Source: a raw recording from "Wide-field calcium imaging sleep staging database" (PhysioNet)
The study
A collection of wide-field GCaMP recordings from 12 mice at 16.81 Hz, in 10 s epochs scored by the authors as wake, NREM sleep, REM sleep or artefact. As its name says, the database is for sleep staging from calcium imaging.

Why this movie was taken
It is one minute of one recording among many, from mouse Ms7, picked by the curators to hold a change of state if there was one; nobody chose it for what it shows, and it may be uneventful. The authors' scores for successive 10 s epochs are NREM, NREM, NREM, awake, awake, NREM. One grey-scale view shows the whole dorsal cortex, front apparently up; single cells are not resolved. Mid-grey is baseline GCaMP signal, white +5.6%, black -5.6%, with one contrast for the whole movie; outside the brain is black. The whole-brain mean appears to have been removed, so shared slow waves are hidden and regions can look opposed. 504 frames cover 0 to 60 s (about 0.12 s apart), each the mean of 2, enlarged 4-fold. Spatial scale and GCaMP version are not given; no stimulus is mentioned.

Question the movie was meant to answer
Does the spatial pattern or size of cortical calcium signals differ between epochs scored as sleep and as wake, and if so where and when?

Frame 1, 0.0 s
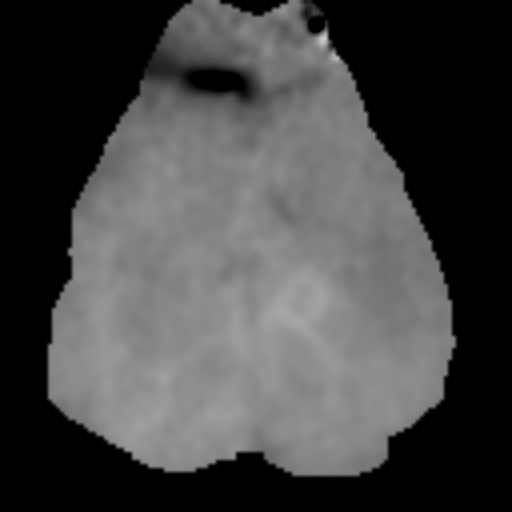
The dorsal cortex of mouse Ms7 is in an epoch its scorers called NREM sleep. Its two hemispheres meet at the midline, with frontal and motor areas toward the front, somatosensory areas to the side, and retrosplenial and visual areas behind. GCaMP brightens when calcium enters active neurons, so each point pools the spiking and synaptic input of many cells, smoothed over tenths of a second. In NREM generally, cortical neurons alternate together between firing and silence, producing slow waves; on waking, neuromodulators such as noradrenaline and acetylcholine break up that rhythm and activity becomes more local. The recording asks whether this switch changes the pattern or size of calcium signals.

At this instant most cortex sits close to baseline. One hemisphere has a weakly raised posteromedial patch, probably retrosplenial or medial parietal, beside slightly lower lateral cortex. With the brain-wide mean apparently removed, a shared slow wave could be passing unseen, so this flatness does not mean silence. The strongest signal, a transverse dark band at the frontal border, is probably not neuronal: its narrow shape, and a fainter line across the midline, suggest blood in a large vein absorbing light, though tissue movement is possible. One frame cannot establish the sleep state.

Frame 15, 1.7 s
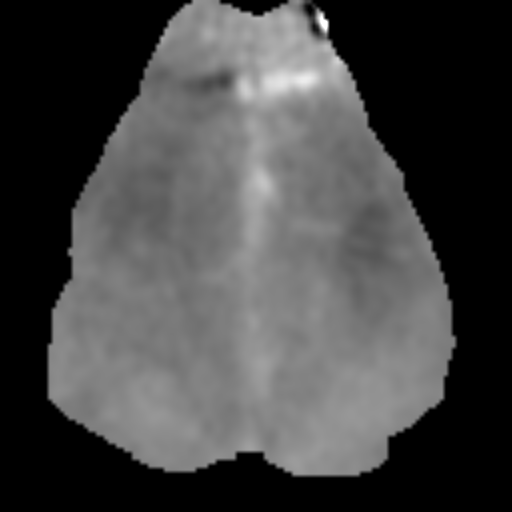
Activity in the two hemispheres shifts together over this interval. From about 0.6 to 1.1 s the posteromedial patch broadens beside the midline, then fades, while lateral cortex on both sides, probably somatosensory, sinks a little below the brain-wide average. Near-mirror changes lasting around a second fit populations coupled through the corpus callosum and shared thalamic input, as in NREM slow activity generally, but they are small.

By 1.7 s a narrow strip brightens along the midline. It follows the superior sagittal sinus, so it may not be neuronal: if tissue over the sinus carries less GCaMP signal, subtracting the mean would make it look bright whenever the whole cortex quietens. A hidden down-state is therefore possible, as is activity in medial frontal cortex, where a small spot grows.

The frontal band fades by 1.1 s, then one half turns bright within about 0.3 s. That is fast for a blood-volume change, so tissue or vessel movement now deserves more weight than I gave it.

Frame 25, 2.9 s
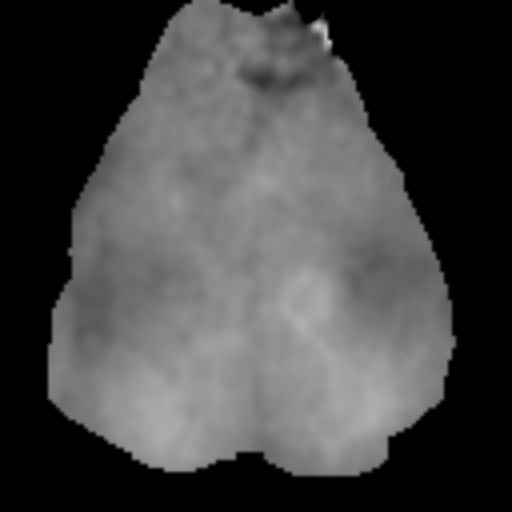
Visual cortex at the back of both hemispheres rises together over about a second, while lateral cortex, probably somatosensory, stays low on both sides and its low zone drifts backward. This front-to-back reorganisation fits slow activity sweeping across coupled areas, as NREM waves do in other recordings. With the mean removed, though, it shows only which areas sit above or below the rest.

The midline strip fades mostly between 2.0 and 2.6 s, as expected if a hidden down-state were ending and the cortex refilling with activity; a change in sinus blood or movement would also do it.

In one hemisphere, medial parietal cortex gains a ring with a thin oblique tail, clear by 2.3 s and still present. Its sharp outline and lack of a mirror partner suggest a vessel or local tissue defect rather than a cortical area.

The halves of the frontal band change separately, one turning from bright to dark by 2.5 s, which further favours a vessel or movement signal over neuronal firing.

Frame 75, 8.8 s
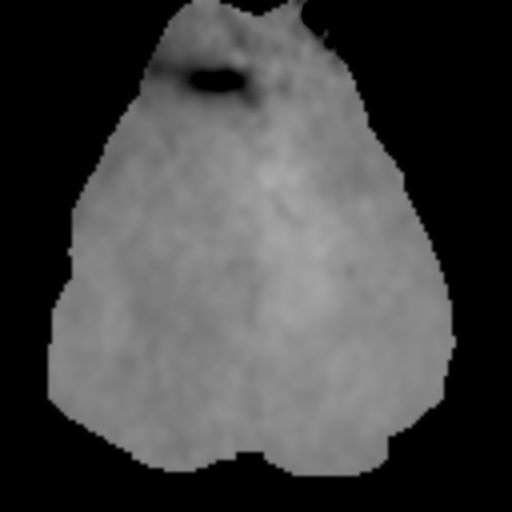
Somatosensory cortex, probably, stays below the brain-wide average on both sides for about five seconds, then rejoins the rest. The paired low zones reach forward toward motor cortex by 5.8 s, then shrink back and are nearly gone at 8.8 s. The visual rise fades unevenly: it declines over several seconds in one hemisphere but stays about 1% above average in the other until nearly 8 s. This bilateral waxing and waning fits coupled populations in the scored NREM epoch. The final flatness could mean that the areas are quiet or that they are active in step, since shared activity is removed.

At 8.0 s one parietal or hindlimb somatosensory site, about a fifth of the brain's width, does something different: it drops more than 2% within about a quarter of a second and is back near its neighbours by 8.2 s, without a mirror partner. That is far too fast for a vessel, so a brief local silence of its neurons is possible.

The parietal ring beside it blurs into a broader patch by 4.9 s, so my vessel-or-defect reading is weaker; local activity is possible.

At the frontal border, one side darkens by 3.8 s, clears by 5.8 s, then darkens beyond the display limit by 8.8 s. Its narrow shape, with a limb bending toward the midline, suggests a vein draining into the sinus. Changing blood volume over seconds is plausible, but movement remains possible.

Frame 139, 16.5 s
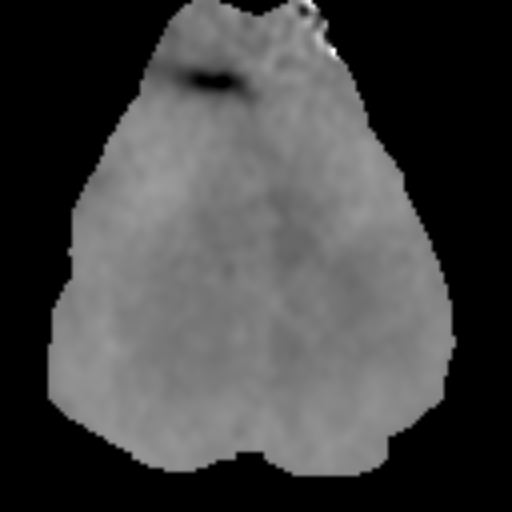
The two hemispheres keep reorganising together, and the cortex's regional balance reverses within the scored NREM period. From 9.7 to 11 s posterior lateral cortex, probably somatosensory, is low again on both sides, so the flatness at 8.8 s was only a pause. The low then moves forward in steps: anterior somatosensory cortex dips near 12 s, much deeper on one side, and motor cortex on both sides from 12.5 to 14.0 s, while posterior cortex is relatively high. A shift that takes about three seconds is slow for a single NREM wave, so successive regional lows, or slow changes in blood volume, are likelier than one travelling wave. By 15.1 s the balance has flipped: posteromedial cortex, probably parietal and retrosplenial, is low on both sides and lateral cortex higher. This reversal is small, and is still largely present at 16.5 s. Callosal and thalamic coupling could keep the two sides in step through these changes.

The one-sided parietal patch persists until 14.0 s, then joins the bilateral low, which favours changing local activity over a fixed defect.

The frontal band stays dark throughout, consistent with sustained venous blood, though flickering at the opposite frontal edge keeps movement possible.

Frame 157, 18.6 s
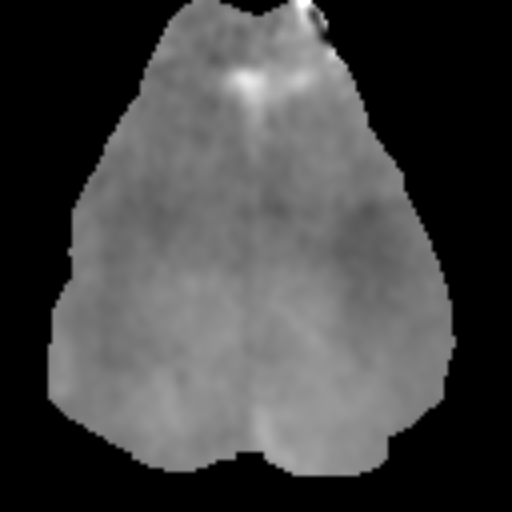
Medial parietal cortex drops out of step with the rest of the cortex, and the drop passes outward within about a second. By 16.8 s a rounded low zone has deepened on each side of the midline. These zones fade by 17.5 s as one lateral area falls, and by 17.9 s lateral cortex, probably somatosensory, is low on both sides while parietal and visual cortex rise. This undoes the balance seen at 15.1 s. The close timing fits a slow wave travelling medial to lateral, as in NREM elsewhere, although separate regional dips, with the shared mean removed, could look the same.

The frontal band fades by 17.9 s, and a bright T, with arms at the frontal border and a stem along the midline, forms by 18.6 s. That shape strongly suggests frontal veins joining the sagittal sinus. Blood clearing from them, movement or a hidden cortex-wide dimming could each brighten it. A thin oblique streak beside the midline, darkest at 17.2 s, is probably a tributary vein.

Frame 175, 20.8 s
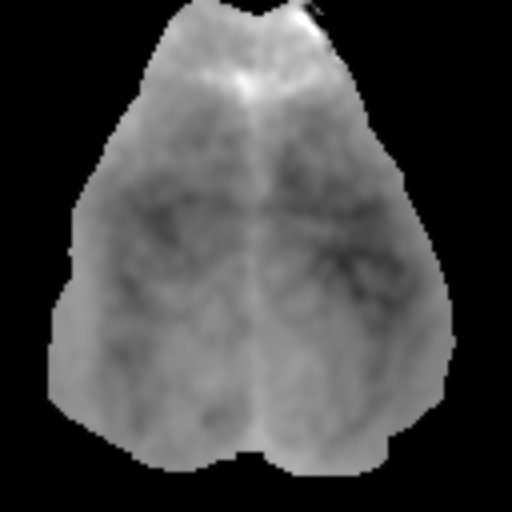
Central cortex on both sides now falls below the brain-wide average, and blood is probably contributing alongside neurons. The drop begins on one side, where lateral cortex, probably somatosensory, darkens steadily until 19.7 s. From 20.0 s the opposite somatosensory area and motor cortex follow, while one lateral margin, the midline and the tissue in front of the transverse frontal vein become relatively high. In mice the rostral rhinal veins run along the border between frontal cortex and olfactory bulb and drain into the front of the sagittal sinus (PMC4466257), so that front tissue is probably olfactory bulb; it would look bright if it did not share a dimming of cortex that the mean subtraction hides. Within the low zone, thin dark branches sharpen by 20.0 s and spread by 20.8 s. Branching like this suggests surface vessels, probably dilating arteries whose extra haemoglobin absorbs light, and a build-up over about a second suits dilation. Such swings are large in NREM (PMC7758068), but a real fall in calcium between the vessels may coincide.

The midline strip, gone at 19.3 s, returns along its whole length as central cortex dims, as expected if the sinus shares little of that dimming.

I earlier read the slow lateral lows as neuronal; some may have been partly blood volume. The cortex is still in scored NREM, so this pattern alone does not show awakening.

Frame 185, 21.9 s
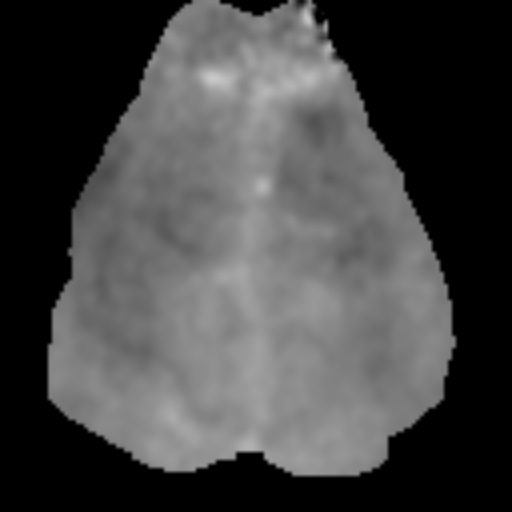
The cortex climbs back toward the brain-wide average from behind forward. Parietal cortex on the deeper side begins to recover soon after 20.4 s, posterior somatosensory cortex there follows from 20.9 s, and anterior somatosensory cortex on both sides recovers mostly after 21.6 s. Region-sized, staggered recovery fits local populations refilling with activity, but this low lasted two to three seconds, longer than one NREM down-state, which belongs to waves of 0.5 to 4 per second (PMC9942432); a cluster of down-states or slow blood volume could stretch it. As it recovers, the low narrows to a rounded zone on each side. The zones are not mirror images: one sits over medial motor cortex and outlasts the other, which lies farther back, probably over forelimb somatosensory cortex. The branching shadows fade too, as expected if dilated arteries were narrowing.

The T of frontal veins and sinus peaks around 21.0 to 21.6 s and collapses as the cortex recovers. A thin curved branch, probably a tributary vein, joins the sinus and brightens with it. This shared timing makes hidden cortex-wide dimming, with vessels contributing little calcium signal, likelier than blood clearing from the veins. Flicker at one frontal edge means movement may contribute. Waking is not evident.

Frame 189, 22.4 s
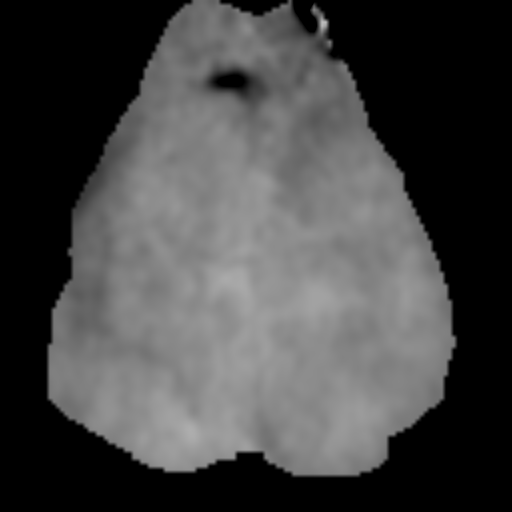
Frontal and somatosensory cortex finish rejoining the brain-wide average within half a second, and parietal and posterior somatosensory cortex of one hemisphere already pass above it, leaving only a faint low over motor cortex on that same side. The midline strip and its bright spot fade in parallel, so this is probably the end of the same slow down-state, with local populations refilling with activity; a shared rise would be removed with the mean. One lateral margin goes the other way, sinking to more than 1% below average, as expected if it does not share the hidden rise.

The frontal vein changes abruptly and locally. A dark spot appears near the midline at 22.1 s, between the still-bright arms of the T, then deepens past the display limit and extends along one arm, with a weak tail toward the sinus, by 22.4 s. Subtracting a cortex-wide rise could help invert the T, but it cannot explain so focal a drop. I therefore gave hidden dimming too much weight for the frontal veins: local blood filling or a small shift of the vein probably contributes. Strong flicker at the opposite frontal edge keeps movement plausible, but does not establish arousal.

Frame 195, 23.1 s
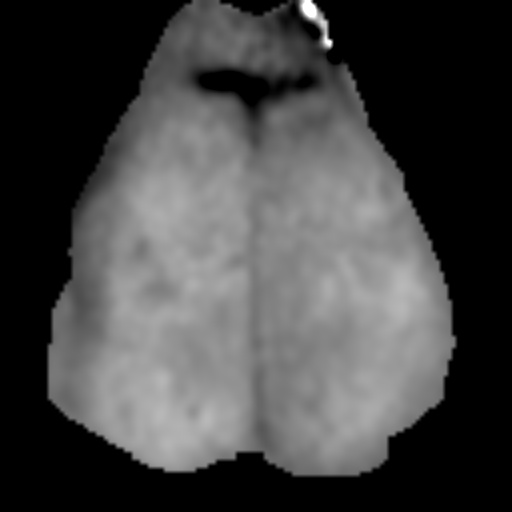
The cortex is probably rising together now, an up-state rebound after the low at 20 to 22 s, with neurons across somatosensory, parietal and visual areas of both hemispheres firing more. The rise itself would be removed with the mean, but what remains is nearly the reverse of the pattern during that low: the tissue in front of the transverse vein (probably olfactory bulb), one lateral margin and the midline, then relatively high, fall below average over about 0.7 s, while central cortex climbs about 1% above it on average and about 2% in visual cortex of one hemisphere and posterior somatosensory cortex of the other. The motor low shrinks to a faint patch. In NREM elsewhere, such rebounds are common.

The sinus darkens as a thin line and becomes continuous to the back by about 22.9 s. The frontal spot lengthens along its arm first, and the opposite arm follows at 22.9 to 23.0 s, completing a dark T. This full inversion restores some weight to the hidden-mean explanation that I had reduced at 22.4 s. The staggered arms and extreme depth still suggest added venous blood or movement. Small dark spots in one somatosensory area may be vessels. None of this establishes waking.

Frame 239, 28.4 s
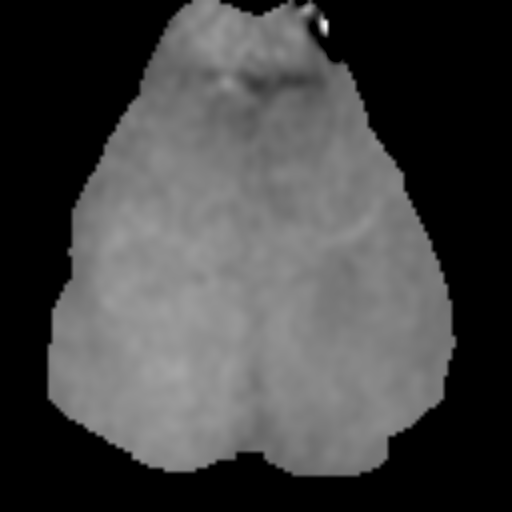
The shared rise peaks, eases and returns once more before the cortex settles. Somatosensory, parietal and visual areas of both hemispheres stand highest near 23.8 s, about 1 to 2% above average, so the strength at 24.0 s belongs to the rise already under way. They fall back by 25.2 s, then rise a second time to peak between 26 and 27 s, a little weaker in most areas. At 25.8 s medial motor cortex lags below lateral cortex on both sides. The sinus darkens along its length at both peaks, along with an oblique tributary, as expected if vessels fail to share a cortex-wide rise that is subtracted. The somatosensory dark spots return in the same places, which fits fixed vessels. Two surges about three seconds apart are slow for single NREM slow waves, so each may bundle several up-states, or partly follow the slow swings in blood volume common in NREM (PMC7758068).

The frontal arms darken on alternating sides, which a hidden mean alone cannot produce, so local blood or movement must add to it. By 28.4 s the cortex is nearly flat, whether quiet or in step. A thin bright curve over one lateral area, visible from 27.6 s, is probably a narrowing surface vessel. Waking is not evident.

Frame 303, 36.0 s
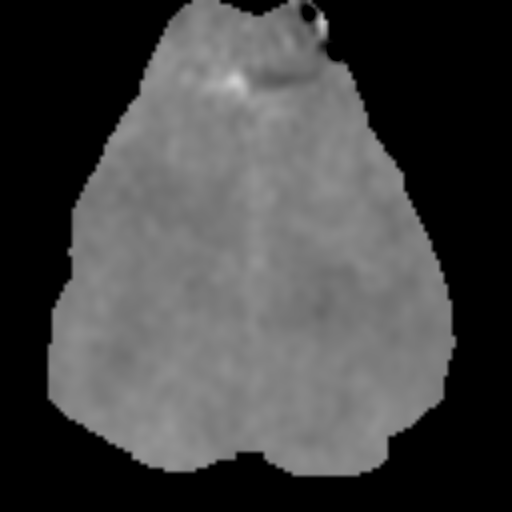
The mouse passes from scored NREM into the first scored-awake epoch at 30 s, and the cortex changes its regional balance around that boundary. Motor cortex on both sides falls to about 1% below the brain-wide average while visual and retrosplenial areas stand about 1% above it, a front-to-back contrast that peaks at 30.0 to 30.3 s. By 31.7 s it is gone: motor cortex has recovered and visual cortex has dropped slightly below average. Arousal signals such as noradrenaline could drive such a change, but motor cortex dipped while posterior cortex stood high at 12.5 to 14.0 s in NREM too, and a 10 s score cannot time the awakening.

At 32.2 to 33.5 s a second low lies mainly over medial motor cortex, deeper in one hemisphere, with lateral cortex about 1% higher at its peak. It then weakens, leaving only faint patches by 36.0 s. This flattening fits neuromodulators breaking up slow waves, so that fewer neurons fall silent together; however, the cortex was as flat at 8.8 and 28.4 s during NREM.

The curved lateral vessel fades by 32.2 s. At the frontal border, a spot beside the midline brightens while the opposite arm darkens again by 36.0 s, so local blood or movement signals persist into scored wake.

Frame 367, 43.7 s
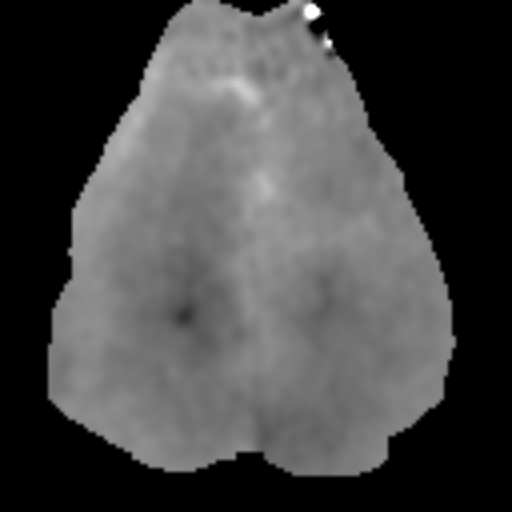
The mouse is scored awake, yet posterior somatosensory and parietal cortex drops below the brain-wide average, so the flattening I linked to arousal at 36.0 s did not last. The low begins in one hemisphere by 36.5 s, is deepest there, near 2%, at about 38.5 s with only a weak partner on the other side, and weakens from 39.8 s. By 43.7 s it has returned, now broader and deeper in the opposite hemisphere. Changing dominance suggests populations that are coupled but partly independent. Quiet wake or drowsiness can carry such slow fluctuations in other recordings; alternatively, dilating vessels could absorb more light, or activity elsewhere could raise the subtracted mean. Similar lows in NREM mean this pattern alone does not separate the states.

Between these lows, at 41.5 s, the parietal site that dipped at 8.0 s drops again. It falls about 2% within about an eighth of a second and recovers in a quarter of a second, just after it had regained the average and without a mirror partner. A local population falling briefly silent could do this in either state; blood vessels could not change so fast.

Within the later low, a compact spot seen at 42.3 s sharpens by 43.7 s, probably a vessel filling with blood. The midline and its oblique tributary brighten from 38.5 s. The frontal vein near the midline darkens from 41.3 s to the display limit and recovers abruptly by 43.7 s, which again favours local blood or movement.

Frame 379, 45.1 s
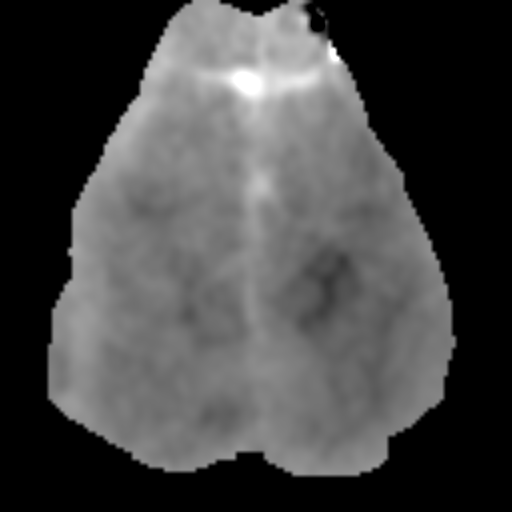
The posterior low changes hemisphere within about a second, while the mouse is still scored awake. Parietal and posterior somatosensory cortex recovers on the side that was deeper at 43.7 s, its compact spot fading, as the opposite side sinks from 43.9 s and dominates by 44.6 s. This supports populations that are coupled but partly independent. Within the new low, dark branches sharpen and stay in place, so dilating surface vessels probably add haemoglobin absorption to any real fall in calcium.

From 44.4 s the sinus and frontal veins brighten, forming a full T by 44.9 s, as smaller lows appear on both sides in more anterior lateral cortex, probably somatosensory. The same combination marked the NREM low at 20 to 22 s, so a hidden cortex-wide dimming is likely again. Slow-wave-like activity may therefore persist in quiet or drowsy wake, and the T cannot serve as a sleep marker. A brief dark spot beside the frontal vein at 43.9 to 44.1 s suggests that local blood or movement also contributes.

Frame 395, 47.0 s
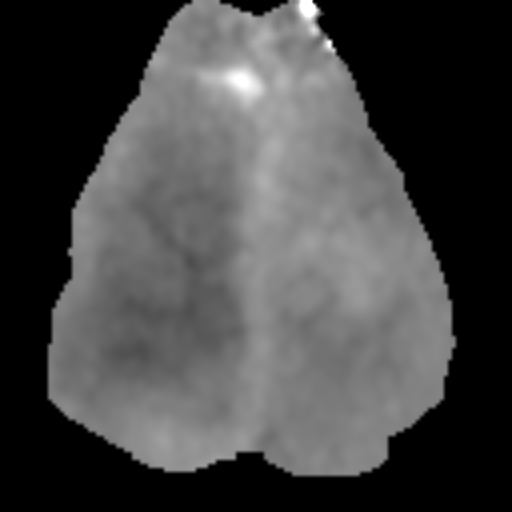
The parietal site that dipped at 8.0 and 41.5 s drops a third time, and within a second the balance between hemispheres reverses, though the mouse is still scored awake. The broader low around it is fading at 45.7 s when the site plunges a further 2% in about a quarter of a second to a smooth-edged zone with a dark core; at least half of that plunge is undone an eighth of a second later, and the rest fades into the shallower low by 46.4 s. So rapid a change suits neurons better than arterial dilation. Off-periods confined to local populations occur in awake rats elsewhere (PMC5593855), but the fall is as fast as the recovery, although GCaMP usually dims slowly after firing stops, so silencing alone may not explain it. The branches outlined before and after it are probably fixed vessels adding absorption.

Across the cortex the frontal veins, sinus and probable olfactory bulb are as bright as at 20.8 s or brighter, so a hidden cortex-wide dimming is probably at its height in scored wake.

By 46.6 s posterior lateral cortex of the opposite hemisphere is sinking, and by 47.0 s the low spans its motor to parietal cortex while the first hemisphere stands higher. With the mean removed, one side may have quietened or the other risen. The midline strip blurs and one frontal arm fades; a shared mean alone would affect both arms alike, so blood or movement probably contributes.

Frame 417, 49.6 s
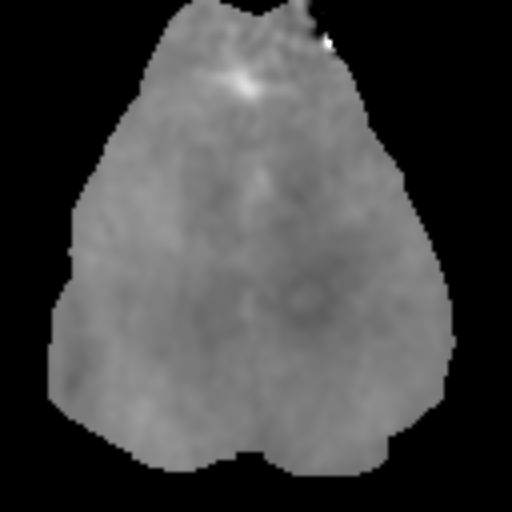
The one-sided low peaks and then collapses, and the hemispheres briefly return to a more symmetric pattern late in scored wake. At 47.5 s the low is deepest over posterior somatosensory and parietal cortex and stops near the midline, while medial cortex across it stands high. It is still deep at 47.7 s, halves by 48.0 s and is almost gone at 48.3 s, as expected if a population in one hemisphere fell quiet and refilled with activity. Branching shadows within it fade too, so vessel absorption probably contributed.

Most cortex is then near baseline until 49.1 s, apart from a lateral posterior margin that stays low and a brief paired dip of motor cortex, about 0.7% on each side, around 48.6 s. By 49.6 s parietal cortex sinks in the hemisphere opposite the earlier low, with medial motor cortex slightly low beside it and only a faint counterpart across the midline. Slow alternation of this kind is compatible with drowsiness but does not prove it.

A parietal ring, probably the one seen early on, reappears by 48.8 s with an oblique tail; I discounted a fixed vessel or tissue defect too readily. The frontal venous spot stays bright as the cortex flattens, again pointing to local blood or movement.

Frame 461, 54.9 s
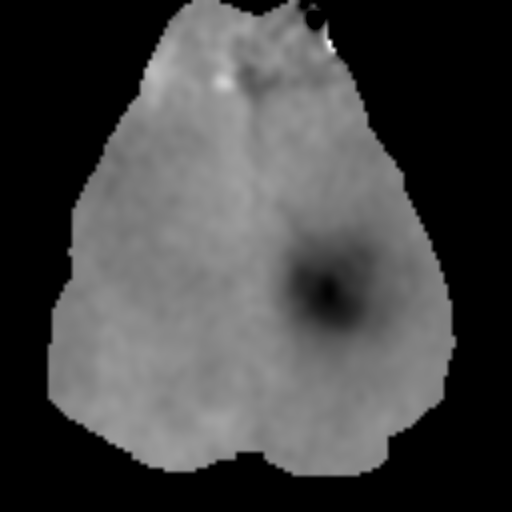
One small posterior population in one hemisphere, probably parietal or hindlimb somatosensory, drops sharply twice more. At 50.5 s the site, already about 1.5% low for over half a second, falls within about an eighth of a second past the display limit at its core, regains half of that within a quarter of a second, and leaves a shallow low that is gone by 51.4 s. At 54.9 s it falls again from a broad low of about 1% that had been present for half a second or more. The same patch, about a fifth of the brain's width and without a clear mirror partner, dropped at 41.5 and 46.0 s, so four drops recur about every 4.4 to 4.5 s. Neurons there may be falling silent together in a local off-period. But the fixed site, stereotyped shape and near-regular spacing also suit an excitable or injured patch: epileptiform events in some GCaMP6 mice are brief, stereotyped and periodically spaced, though those are bright (PMC5604087). No brightening precedes the drops here. Vessel absorption may deepen the notched core.

Between drops, the opposite hemisphere sinks at 52.2 s up to the midline, then mostly recovers. One frontal venous arm is dark at 50.5 s, and a dark patch near the midline returns by 54.0 s, so local blood or movement persists.

Scored NREM begins at 50 s, but these focal drops span both scores and cannot mark it.

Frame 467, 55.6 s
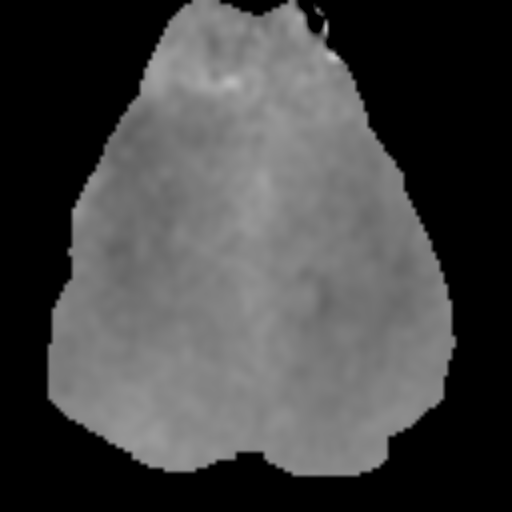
The focal posterior population recovers within about a quarter of a second, back into a shallower low that was already there, while the opposite hemisphere sinks more slowly. The deep core halves by 55.0 s and is nearly gone by 55.1 s, much faster than an artery narrows, so calcium returning to silenced neurons is a likelier cause. Around it, parietal and posterior somatosensory cortex stood about 1% low before the drop; this low deepens only slightly, lasts until 55.3 s and then fades. Lateral motor and somatosensory cortex across the midline then sinks gradually, and is deepest so far at 55.6 s. The sharp drop is therefore an event riding on a slower regional low, rather than the source of it. Exchange between the hemispheres through the callosum could produce the later contralateral dip, but independent dips could too.

The parietal ring emerges with a dark lateral rim where the core lay, and its oblique tail shows at 55.0 s. This strengthens the case for a fixed vessel or tissue defect there, perhaps explaining the notch. The frontal midline dark patch clears by 55.5 s, probably through blood or movement.

